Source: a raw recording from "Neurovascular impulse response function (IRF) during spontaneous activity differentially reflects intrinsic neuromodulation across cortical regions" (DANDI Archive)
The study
The authors use widefield imaging of dorsal cortex in awake, head-fixed mice to ask whether the coupling between spontaneous neuronal activity and haemodynamics depends on neuromodulation. Pupil size, whisking and body movement track arousal.

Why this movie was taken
It is one of many resting-state recordings, a control with a mutant GRAB-NE sensor designed not to respond to norepinephrine. Female C57BL/6 mouse B6_248, windows over both hemispheres, anterior up (the picture may be rotated or mirrored). Left panel: mutant GRAB-NE fluorescence, -3 to +3% dF/F. Right panel: total haemoglobin (blood volume, from reflectance), -2.7 to +4.0 uM; dilating vessels brighten. Calcium is not shown. Both panels show the same field as change from each pixel's clip median, brighter being more; outside the exposed cortex is black. No stimulus. The clip lasts 54 s in 181 frames (0.3 s apart; every second frame is interpolated). Body movement and whisking were above their medians from about 24 to 36 s, and again at 42-44 s; pupil diameter drifted from 74 to about 64% of eye diameter. Fluorescence was corrected for haemoglobin absorption, but vessel artefacts can remain; motion and bleaching were not corrected. Images are smoothed, single cells are not resolved, and the scale is not recorded.

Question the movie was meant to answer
Does the mutant sensor's signal change during spontaneous activity, and how does it compare in time and place with blood volume and behaviour?

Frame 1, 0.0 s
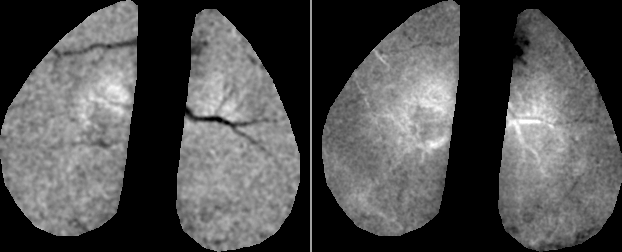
Two exposed cortical hemispheres are at work here: neurons and glia, fed by pial arteries that branch over the surface and dive inward, and drained by veins. Local activity normally relaxes arteriolar smooth muscle, so vessels dilate and blood volume rises within a second or two. Arousal adds a brain-wide influence, because locus coeruleus axons release norepinephrine across cortex, which in other work often constricts vessels, although its net effect on flow varies (PMC12516802). Here the sensor should not respond to norepinephrine, so any change in its fluorescence should reflect haemoglobin absorption, tissue autofluorescence, movement or another non-ligand effect. The recording tests how large those are.

At the start, both hemispheres hold extra blood near the midline, about midway along the window, where total haemoglobin is about 2 uM above its median. The surface vessels standing out there thicken toward the midline, so they are probably veins draining to the sagittal sinus. The bilateral match suggests a shared drive, neural or arousal-related, although calcium is not shown. The mutant sensor sits nearer its median over most of cortex, but it is higher in the same medial region, more clearly in one hemisphere. Along the blood-rich venous trunk of the other hemisphere it is sharply low, as expected if absorption is incompletely corrected. The medial rise may likewise be haemodynamic residue; it cannot be norepinephrine binding if the mutation works as designed.

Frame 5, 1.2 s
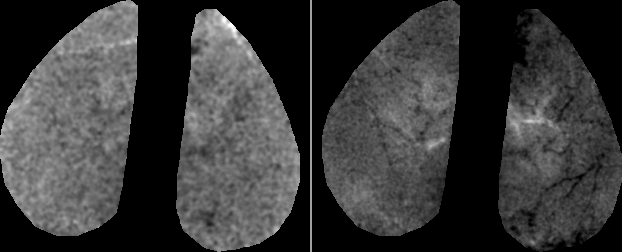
Both hemispheres lose blood volume together, mostly between 0.6 and 1.2 s. Average total haemoglobin falls by more than 1 uM in that step, and a branching vessel tree in the posterolateral cortex of one hemisphere drops below its median. The veins near the midline also lose blood but stay raised, which probably means an earlier filling is ending while blood is still draining out. Arteriolar smooth muscle regaining tone, or a brain-wide vasoconstrictor drive, would look similar, and nothing here separates them.

The mutant sensor rises over the whole cortex at 0.6 s, before the main blood loss, then falls with it at 1.2 s. Its medial elevation fades along with the blood volume, as expected for haemodynamic residue, though one decline cannot prove it. The sharply low line along the venous trunk largely vanishes while the vein stays blood-rich. That line runs slightly to one side of the extra blood, so it may be a neighbouring vessel or one vein slightly displaced; local blood volume alone may not explain its signal. An anterior vessel also switches from low to high, and the anterolateral window edge of the other hemisphere brightens, probably through imperfect correction or movement.

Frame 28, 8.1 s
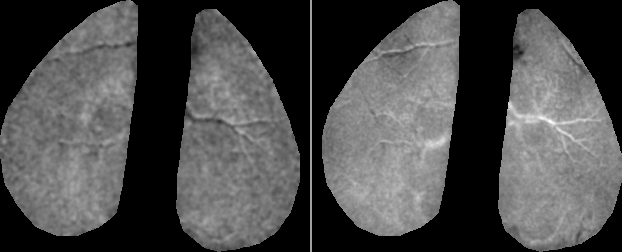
Blood volume recovers across both hemispheres, in phases. Total haemoglobin refills first in the medial cortex of one hemisphere, spreads to both by 3.6 s, partly subsides by 4.8 s, then stays mostly above its early low. The posterolateral tree that had lost blood fades into its surroundings, so the first dip has probably ended, consistent with spontaneous changes in arteriolar tone, although calcium is unseen.

At 7.8 s every large vessel suddenly acquires one light and one dark edge, in the sensor as well as in haemoglobin, so the brain has probably shifted slightly. Body movement was mildly raised then (2.5 mV over 6-8 s, against a median of 1.8). The trunk that tapers away from the midline and an anterior vessel in the other hemisphere stand out mainly for this reason, not because they have filled; the state at 8.1 s is interpolated and cannot show when filling begins. Their thick medial ends suggest veins draining toward the sagittal sinus.

The mutant sensor rises diffusely with blood volume near 1.8 and 3.6 s and falls by 4.8 s, without norepinephrine binding if the mutation works; overcorrection is one possible cause. Along the venous trunk it stays low from 2.4 to 6.6 s while that vein holds slightly extra blood, as undercorrected absorption would produce, so the error differs between tissue and vein.

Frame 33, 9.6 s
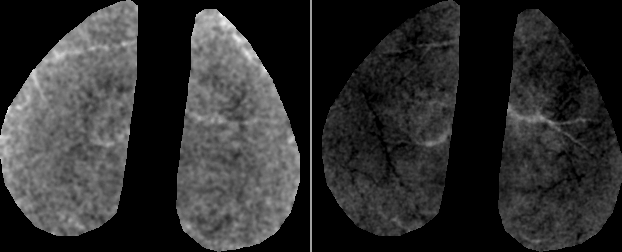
Both hemispheres fill with blood at 8.4 s, then lose it quickly, falling about 3 uM to well below their medians by 9.6 s. The filling follows mildly raised body movement (6-10 s), so it may be movement-linked. The order favours different behaviour in arteries and veins. The trees widening toward the midline swell briefly and remain relatively blood-rich, as veins would, whereas branching vessels in the lateral and posterior cortex are blood-poor from 9.0 s onward. The latter are probably middle cerebral artery branches constricting, with veins emptying later and more passively. A brief rise in venous or intracranial pressure could explain the filling, and a brain-wide vasoconstrictor drive the fall, but neither is measured here.

The mutant sensor does not follow blood volume in a fixed way. Its low venous signal at 8.4 s becomes high by 9.0 s, while the trunk still holds extra blood. By 9.6 s it dims with the blood in medial cortex, as overcorrection would produce, but stays near its median at the blood-poor lateral margins. Imperfect correction is likely, since norepinephrine binding should be absent.

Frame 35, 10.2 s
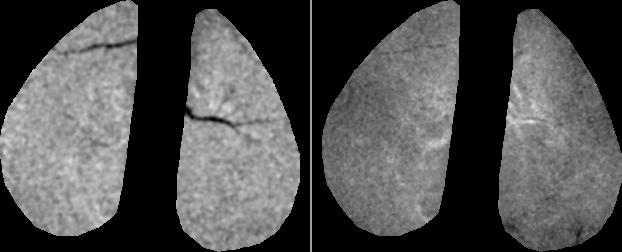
Both hemispheres refill with blood within 0.6 s, reversing the fall that ended at 9.6 s. Total haemoglobin rises almost everywhere, most in medial cortex, and the blood-poor lateral tree and its posterior branches merge into the surrounding tissue. The lateral margins lag. So fast a reversal weakens my suggestion of a sustained, brain-wide constrictor drive, which should outlast it. Arterioles relaxing could contribute, but a pressure swing or undersampled breathing fits the speed better; vessels show no paired edges, so brain movement is a poor explanation. The intermediate state at 9.9 s is probably interpolated, so it cannot order arteries before veins.

The mutant sensor rises diffusely as blood volume returns, while the anterior vein and the opposite venous trunk become sharply low. Both veins have gained about 2 uM of blood since 9.6 s, although the anterior one no longer stands out from its tissue, so undercorrected absorption could lower their signal. Yet the anterior vein held nearly as much blood at 9.0 s, when its sensor was high, so blood volume alone cannot explain the reversal. A change in venous oxygenation or miscorrected absorption could; norepinephrine binding should not.

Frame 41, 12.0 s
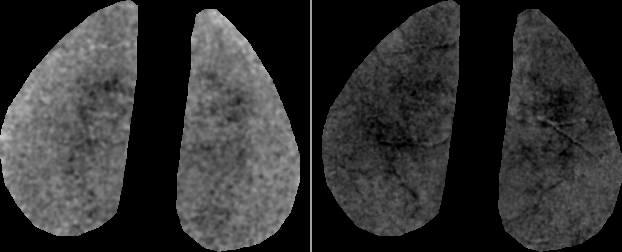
Both hemispheres fill with blood until 10.8 s, when medial and posterior vessels stand out, then lose it by 11.4 s and fall well below their medians by 12.0 s. The previous peak and trough came at 8.4 and 9.6 s, so filling and emptying seem to repeat after about 2.4 s. That is faster than typical spontaneous vasomotion (0.05-0.25 Hz, PMC12361817), so my earlier reading of separate episodes of arteriolar constriction and dilation now looks less likely. Pressure swings linked to breathing are possible. Head-fixed mice breathe about 2.5 times a second (PMC6893036), too fast to follow here, so a slow beat would require unusually steady breathing, and two cycles could arise by chance. Body movement has returned close to its median.

The mutant sensor dims as blood volume peaks and recovers as it falls, which suggests undercorrected absorption. By 12.0 s, however, its medial signal is low while blood is scarce, so the relation still varies. The anterior vein and opposite trunk switch from low to high between 10.8 and 11.4 s, then fade. Such synchronous venous reversals suggest oxygenation changes, miscorrection or slight brain movement, without norepinephrine binding.

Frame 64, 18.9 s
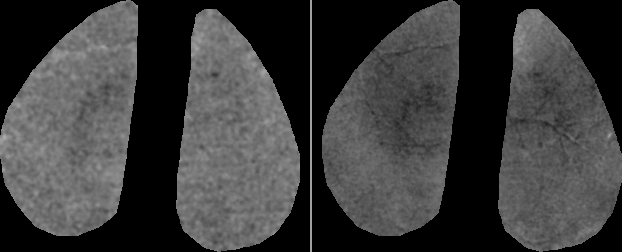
Blood volume makes one more, weaker swing: total haemoglobin only regains its median near 13.2 s and falls again by 14.4 s. The swings then become small and irregular, and average blood volume settles close to its median by 17.4 s. The repeat at about 2.4 s therefore lasts three cycles at most, too few to establish a rhythm or to name breathing as its source.

Beneath it runs a slower change. Medial cortex stays blood-poor in both hemispheres even when lateral and posterior cortex refills, nearly recovers by 17.4 s, then falls again by about 1 uM in one hemisphere. Locally raised arteriolar tone, perhaps from reduced neural activity, could cause this. The venous trunk is blood-rich at 13.2 and 13.8 s; at 14.4 s it only exceeds the emptier tissue around it, and by 18.9 s it is blood-poor, perhaps draining later.

The mutant sensor dims broadly at 13.2-13.8 s and again near 16.5 s, but it is also low in the blood-poor medial cortex, so my earlier undercorrection reading cannot hold everywhere. The trunk's signal is very low at 13.2 s, level with tissue at 13.8 s and slightly above it by 14.4 s, an early change while the vein is still blood-rich, again pointing to oxygenation or miscorrection.

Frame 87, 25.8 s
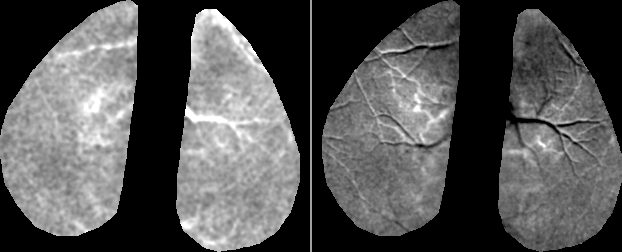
Cortical blood flow shifts abruptly as the animal enters its main movement bout (from about 24 s). Before it, blood volume rises once, briefly, at 19.8 s, when posterolateral branches of one hemisphere fill; medial cortex otherwise stays blood-poor until 24 s. By 24.6 s blood volume is up about 1 uM across both hemispheres and the large veins look blood-filled. At 25.8 s the venous trunk falls far below its median, while thin branching vessels and patches of medial cortex gain blood. Dilating arterioles, perhaps serving movement-related activity, would explain these gains, so some medial vessels are arteries. Large draining veins lose haemoglobin early in locomotion in other mice, before arteries fill (PMC11931294), and the same may happen here. Paired light and dark vessel edges, strongest at 25.2-25.8 s, show that brain movement contributes.

The mutant sensor also changes strongly: it dims broadly at 23.4 s, just before the bout, becomes very low along the blood-filled veins at 25.2 s, then rises everywhere by 25.8 s as the veins turn high. Its medial patch brightens with blood, suggesting overcorrection, whereas the veins reverse oppositely to haemoglobin, suggesting undercorrection or movement. If the mutation works, this behaviour-locked rise is not norepinephrine.

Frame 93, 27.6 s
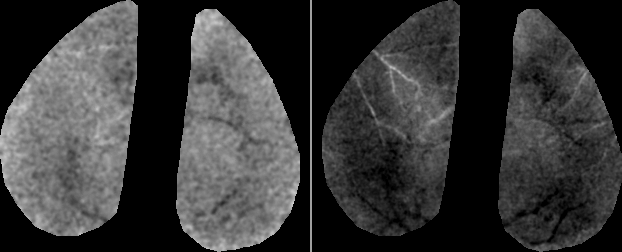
Cortical arteries and the tissue they feed part company as movement continues. Total haemoglobin stays raised along a tree that enters from the lateral margin and narrows medially, probably dilated middle cerebral artery branches, while surrounding cortex empties. The opposite anterior cortex darkens by 26.4 s, then lateral and posterior cortex. By 27.6 s the medial gains have largely gone, posterior vessels, probably veins, are blood-poor, and the tree itself is fading. Only the medial vessels that widen toward the midline should be read as veins.

Microvessel constriction or veins squeezed by raised intracranial pressure could empty the tissue. Native norepinephrine may still act on vessels, since only the sensor is mutated.

The mutant sensor peaks along the veins at 26.4 s, after their haemoglobin deficit has mostly faded, then collapses by 27.0 s. By 27.6 s it is low in blood-poor posterior cortex and faintly so along the trunk, opposite to undercorrected absorption. Oxygenation, miscorrection or movement remain likelier than ligand binding.

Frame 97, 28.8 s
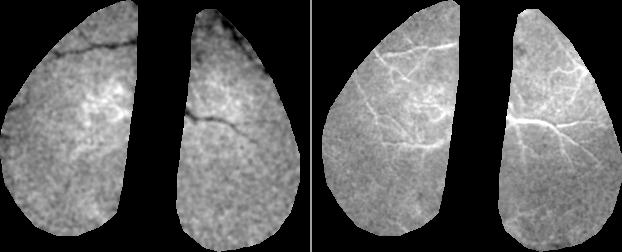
The large veins empty and then refill while movement continues. Haemoglobin along the venous trunk and its tributaries falls far below median by 28.2 s, and the opposite veins darken against their tissue; by 28.8 s all are well above median. Tissue refills throughout, so the trunk empties after the tissue has begun recovering. This suggests passive drainage or a pressure squeeze followed by refilling, probably linked to movement or breathing. Branches of different orientation change together, so sideways brain movement alone fits poorly, though a focus shift or oxygenation change could contribute. Arterial branches entering laterally refill with the tissue: those of one hemisphere gain blood by 28.2 s, before the veins refill, and the other side recovers from its own deficit by 28.8 s. Renewed arteriolar dilation or returning pressure would both do this.

The mutant sensor turns sharply low along the trunk and anterior vein at 28.8 s, opposite to haemoglobin, yet barely rises during the 28.2 s deficit; undercorrected absorption is therefore incomplete as an explanation. Medial cortex instead brightens in both hemispheres as blood returns, suggesting overcorrection there. Norepinephrine binding should explain neither.

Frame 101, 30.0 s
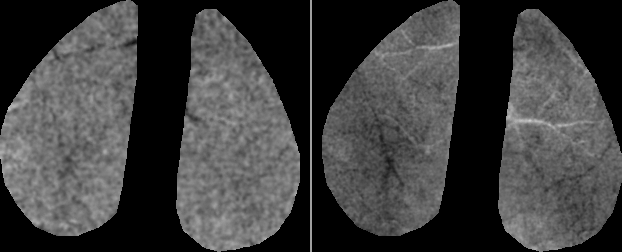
Cortical arteries lose blood before the large veins do, while movement continues. Total haemoglobin falls from posterolateral cortex forward, and by 30.0 s branching trees there are blood-poor in both hemispheres. One lateral branch that was 1.7 uM above its median at 28.8 s is now about 1 uM below it, so its filling lasted about a second. The venous trunk and anterior vein fade but stay raised, as expected if arteries constrict or receive less pressure while veins drain passively. The same pattern appeared at 9.6 s. Native norepinephrine could contribute, but a fall this fast also fits a pressure swing, and neither is measured.

The mutant sensor's medial rise disappears with the local blood, and its signal is faintly low along one blood-poor posterior tree, both suggesting overcorrection. Its low venous signal vanishes by 29.4 s and partly returns by 30.0 s while those veins remain blood-rich, so blood volume alone still cannot explain it. Oxygenation, miscorrection or slight movement remain likelier than ligand binding.

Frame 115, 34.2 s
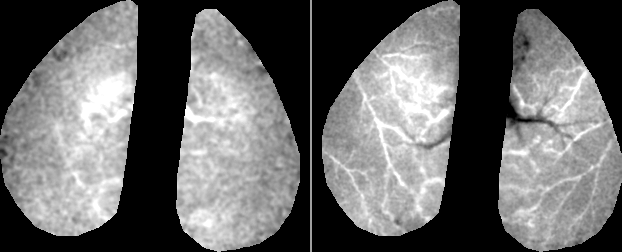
Cortical arteries swell abruptly late in the movement bout, after the whole cortex and then its veins have emptied. Blood volume first recovers from the 30.0 s trough, and a tortuous vessel in medial cortex of one hemisphere fills by 31.8 s. Tissue, arterial branches and veins all lose blood by 33.0 s; at 33.6 s tissue is recovering while the large veins remain in deep deficit, and at 34.2 s branching arteries gain blood across both hemispheres while the venous trunk stays poor. Venous emptying precedes arterial swelling, so compression by swollen arteries cannot have started it; in other mice an early fall in large draining veins likewise precedes arterial filling during locomotion and may make space for it (PMC11931294). Smooth-muscle relaxation may contribute, but the speed suggests a pressure surge as well. The arteries gain blood without paired dark edges, so sideways brain movement is not the main cause. The tortuous medial vessels fill separately from the veins and are probably arteries.

The mutant sensor's medial patch rises, fades and returns strongly with local blood, even along some arteries, favouring overcorrection. The venous trunk, however, turns high by 31.2 s, before its deep blood deficit, so oxygenation or movement probably contributes. This large signal during movement should not be norepinephrine binding.

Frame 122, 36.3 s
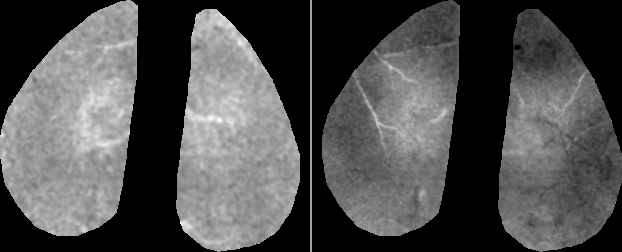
Medial cortex takes in a large surge of blood, then empties as the movement bout ends. Total haemoglobin rises until 34.8 s, when the tissue between the vessels fills as well as the branching arteries, most strongly in one hemisphere, where it reaches the top of the displayed range (4 uM or more), while anterior cortex is already losing blood. Such regional divergence fits local arteriolar dilation, perhaps serving movement-related activity, better than the pressure surge I favoured at 34.2 s. Posterior and finer branches fade first; by 36.3 s extra blood remains mainly along lateral arterial segments and in medial cortex, as if tone were returning. The venous deficit fades by 35.4 s, probably as the added blood drains through.

The mutant sensor's medial signal peaks at 34.8 s with local blood and fades with it, supporting overcorrection. Its high venous signal outlasts the deficit, however, so oxygenation, miscorrection or movement probably contributes. Norepinephrine binding should explain neither.

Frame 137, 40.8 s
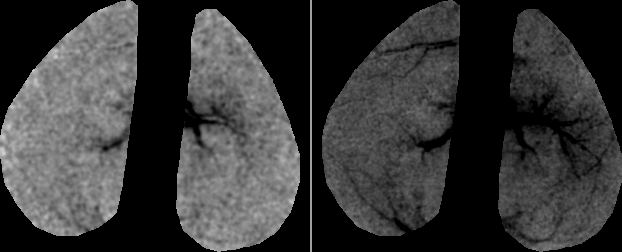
The large veins of both hemispheres lose blood signal abruptly, after a quiet recovery from the movement bout. Medial and lateral gains fade by 37.2 s, and one posterolateral branch, probably an artery, stays blood-rich until 38.4 s. The core of the venous trunk is mildly blood-poor until 39.6 s and close to its median at 40.2 s. Within the next 0.6 s it, its tributaries, the anterior vein and posterior veins fall far below median, reaching the bottom of the displayed range, while lateral tissue dims less. Their convergence toward the midline fits drainage into the sagittal sinus. A drop in venous pressure, perhaps from a deep breath, could empty them. In other mice large draining veins also lose haemoglobin around locomotion onset, before arteries fill (PMC11931294), so an early response to the 42-44 s movement is possible; altered oxygenation could mimic either. The veins darken without paired light edges, which fits poorly with sideways movement.

The mutant sensor falls along the trunk and opposite medial veins together with haemoglobin, suggesting overcorrection, so my earlier undercorrection reading for veins cannot be general. The anterior vein's sensor barely changes, so the error also varies by vessel. A vein-shaped loss, without matching tissue change, is not expected from norepinephrine signalling.

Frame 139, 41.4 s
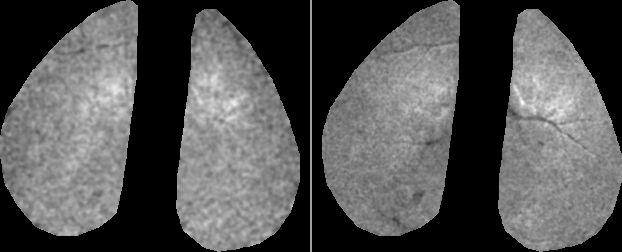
Both hemispheres refill with blood within 0.6 s, so the venous emptying was brief. The venous trunk, its tributaries and the posterior veins recover most of their haemoglobin signal, and only the trunk's core and some medial and posterior segments remain low. So rapid a rebound supports a transient pressure swing, perhaps a breath, although altered oxygenation or a brief focus shift could look similar. The state at 41.1 s is probably interpolated and cannot order veins and tissue.

Medial cortex just anterior to the trunk goes beyond recovery: tissue and fine vessels, probably arterial, gain blood, with a weaker match in the other hemisphere. This precedes the 42-44 s movement, so arterioles may be starting to dilate with rising arousal or neural activity, but a pressure rebound fits the speed as well.

The mutant sensor brightens in the same medial patches and loses its dark venous pattern, again following blood as overcorrection would. The anterior vein becomes slightly low as its haemoglobin recovers, so the error still differs by vessel.

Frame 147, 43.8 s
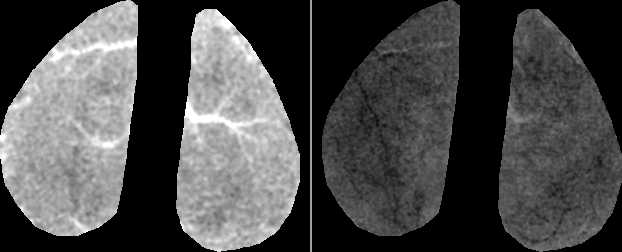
The large veins first refill, then cortical arteries and tissue lose blood together as the animal moves (42-44 s). At 42.0 s the trunk and the opposite medial vein are more than 2 uM above median, completing their rebound. Total haemoglobin then falls everywhere by 42.6 s, after lateral cortex had begun to fade. A branching lateral tree, probably middle cerebral artery branches, emerges blood-poor by 43.2 s and deepens until 43.8 s, while the anterior vein and the trunk stay relatively spared. Arteriolar constriction with slower venous drainage fits this progressive fall, and native norepinephrine released with arousal could drive it, but a pressure drop remains possible. The medial gain I read at 41.4 s as possible early dilation fades by 42.6 s, so a brief rebound now looks likelier.

The mutant sensor brightens strongly along the large veins at 42.0 s, together with their blood, weakens by 42.6 s, then rises about 1% across both hemispheres at 43.8 s as blood falls. The broad rise suggests undercorrected absorption, so overcorrection is not general even in tissue, and the same veins are sensor-high at 42.0 and 43.8 s with very different blood content, which points to oxygenation or movement. Without ligand binding, the control still yields a large movement-locked signal that could mimic norepinephrine release; inert GFP likewise rises about 1% at locomotion onset (PMC12119086).

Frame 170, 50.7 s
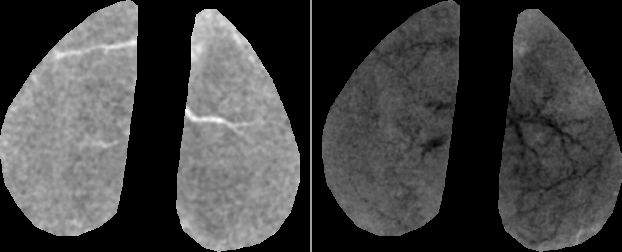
Cortical blood volume recovers within 1.2 s after movement, so the sustained norepinephrine-driven constriction I considered at 43.8 s now looks less likely than a brief pressure swing. A slower medial deficit then develops, centred on the midline veins and deeper in one hemisphere, evident at 46.2 and 47.4 s while lateral tissue stays fuller, perhaps from raised local arteriolar tone or venous drainage. The large veins become strongly blood-poor at 48.6 s. By 49.2 s medial tissue and tortuous vessels, probably arteries, fill strongly in one hemisphere and weakly in the other, repeating the order of venous emptying then arterial filling seen at 33.6-34.2 and 40.8-41.4 s. They empty by 50.7 s as the whole cortex loses blood. The lateral branch that was blood-rich at 46.2 s is now blood-poor.

The mutant sensor dims broadly at 46.2 s, then brightens medially with blood at 49.2-49.8 s and fades with it; overcorrection fits. Body movement and whisking were above their medians at 48-50 s, so this rise may be movement-linked too. The anterior vein's sensor is high at both 43.8 and 50.7 s, when that vein is blood-poor, as undercorrected absorption would produce. Norepinephrine binding is not needed.

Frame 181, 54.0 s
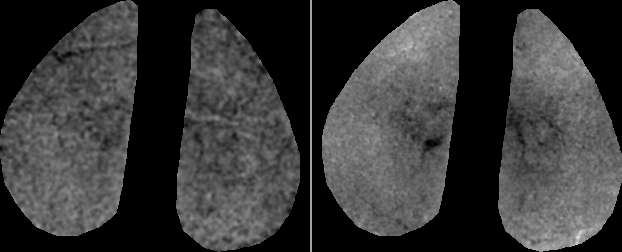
Cortical blood volume now diverges by region, with lateral and anterior cortex refilling while medial cortex empties in both hemispheres. Total haemoglobin recovers by 51.6 s, when lateral branches, probably arteries, fill. After a fall at 52.2 s, the medial deficit reaches about 1.4 uM by 52.8 s, then partly eases by 54.0 s. The bilateral focus suggests raised local arteriolar tone, perhaps from reduced neural activity, with faster pressure-like swings riding on top.

Averaged over cortex, the mutant sensor now moves opposite to blood: high at 50.7 s and near its median at 52.8 s, when blood is scarcer, and about 1% low at 51.6 and 54.0 s, when it is fuller. That suggests undercorrected absorption in this quiet interval, unlike the medial rise with blood at 49.5 s. The blood-poor medial patch is also sensor-low at 53.4 s, so the error differs locally. The anterior vein's lateral end darkens beside a fading bright segment, so oxygenation or slight movement may contribute. Body movement is near its lowest here, so the control varies with blood and vessels even at rest, without needing norepinephrine binding.

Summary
Pial arteries supply both cortical hemispheres and large veins drain toward the midline, so blood volume reflects arteriolar tone, venous drainage and pressure. Blood volume changed on at least two timescales. Brief bilateral swings, with peaks at 8.4, 10.8 and about 13.2 s and many later ones, were faster than typical vasomotion and may reflect pressure, breathing or movement. Slower changes centred on medial cortex, which was blood-rich at 0 s, blood-poor from about 12 to 24 s and again around 52-53 s.

During the main movement bout (24-36 s) the large veins emptied at 25.8, 28.2 and 33-33.6 s, refilling in between. Medial tissue and arteries then filled strongly by 34.8 s, probably through arteriolar dilation, and emptied as movement ended. Veins lost signal abruptly at 40.8 s and were overfilled by 42.0 s. Blood volume fell broadly during the 42-44 s movement and recovered soon afterwards.

The mutant sensor varied throughout, by about 1% over the whole cortex and up to 3% or more along veins and in medial cortex, although it should not bind norepinephrine.

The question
Yes, the mutant sensor's signal changes, and the movie shows this clearly; the cause is only partly resolved. Its relation to blood volume depends on place. In medial cortex the two rise and fall together (r about 0.8 in one hemisphere, 0.6 in the other), as overcorrection would produce. At the lateral and anterior margins they tend to oppose each other (r about -0.2 to -0.5), as undercorrection would produce, and over the whole cortex they are only weakly related (r about 0.25). Large veins follow no fixed rule: the trunk's sensor is low when blood-rich at 28.8 s and low when blood-poor at 40.8 s. Three other control recordings, one from this mouse, show a similar map, with positive central cortex and weaker or negative margins and veins, so the error is systematic.

The sensor also follows behaviour. In 2 s averages it rises with body movement and whisking (r about 0.6), but not with pupil diameter (r near 0); the other controls show the same sign for movement (r 0.45 to 0.7). The medial rise at 49.5 s coincides with a smaller movement at 48-50 s. Changes of about 1% also occur at rest (1.8, 13.8, 54.0 s), so movement is not required. Inert GFP also brightens by about 1% at locomotion onset in other mice (PMC12119086). Residual absorption, oxygenation and movement cannot be separated; no downward drift suggests bleaching, and correlations from one short clip are only suggestive.

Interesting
First, large veins empty just before medial arteries fill, within 0.6 s, at 33.6-34.2, 40.8-41.4 and 48.6-49.2 s. Draining veins lose haemoglobin early in locomotion in other mice, perhaps making space for arterial blood (PMC11931294). The order is clear here, but pressure, breathing or oxygenation could also produce it. Separate oxy- and deoxyhaemoglobin maps, vessel-diameter imaging and respiration recordings would distinguish them.

Second, blood volume seems to cycle every 2.4 s from 8.4 to 14.4 s, but the repeat does not persist through the clip and is no stronger than irregular fluctuations can give. Breathing is too fast to follow at the effective 0.6 s sampling. Confidence in a true rhythm is low. Uninterpolated, faster imaging with respiration and blood pressure recordings would test it.

Third, medial cortex fills and empties apart from lateral cortex in both hemispheres (34.8, 52.8 s). Medial networks may drive their own arterioles, or vascular supply may differ. I am fairly confident of the pattern, not the cause. Simultaneous calcium imaging, then adrenergic blockade, would test neural and norepinephrine contributions.

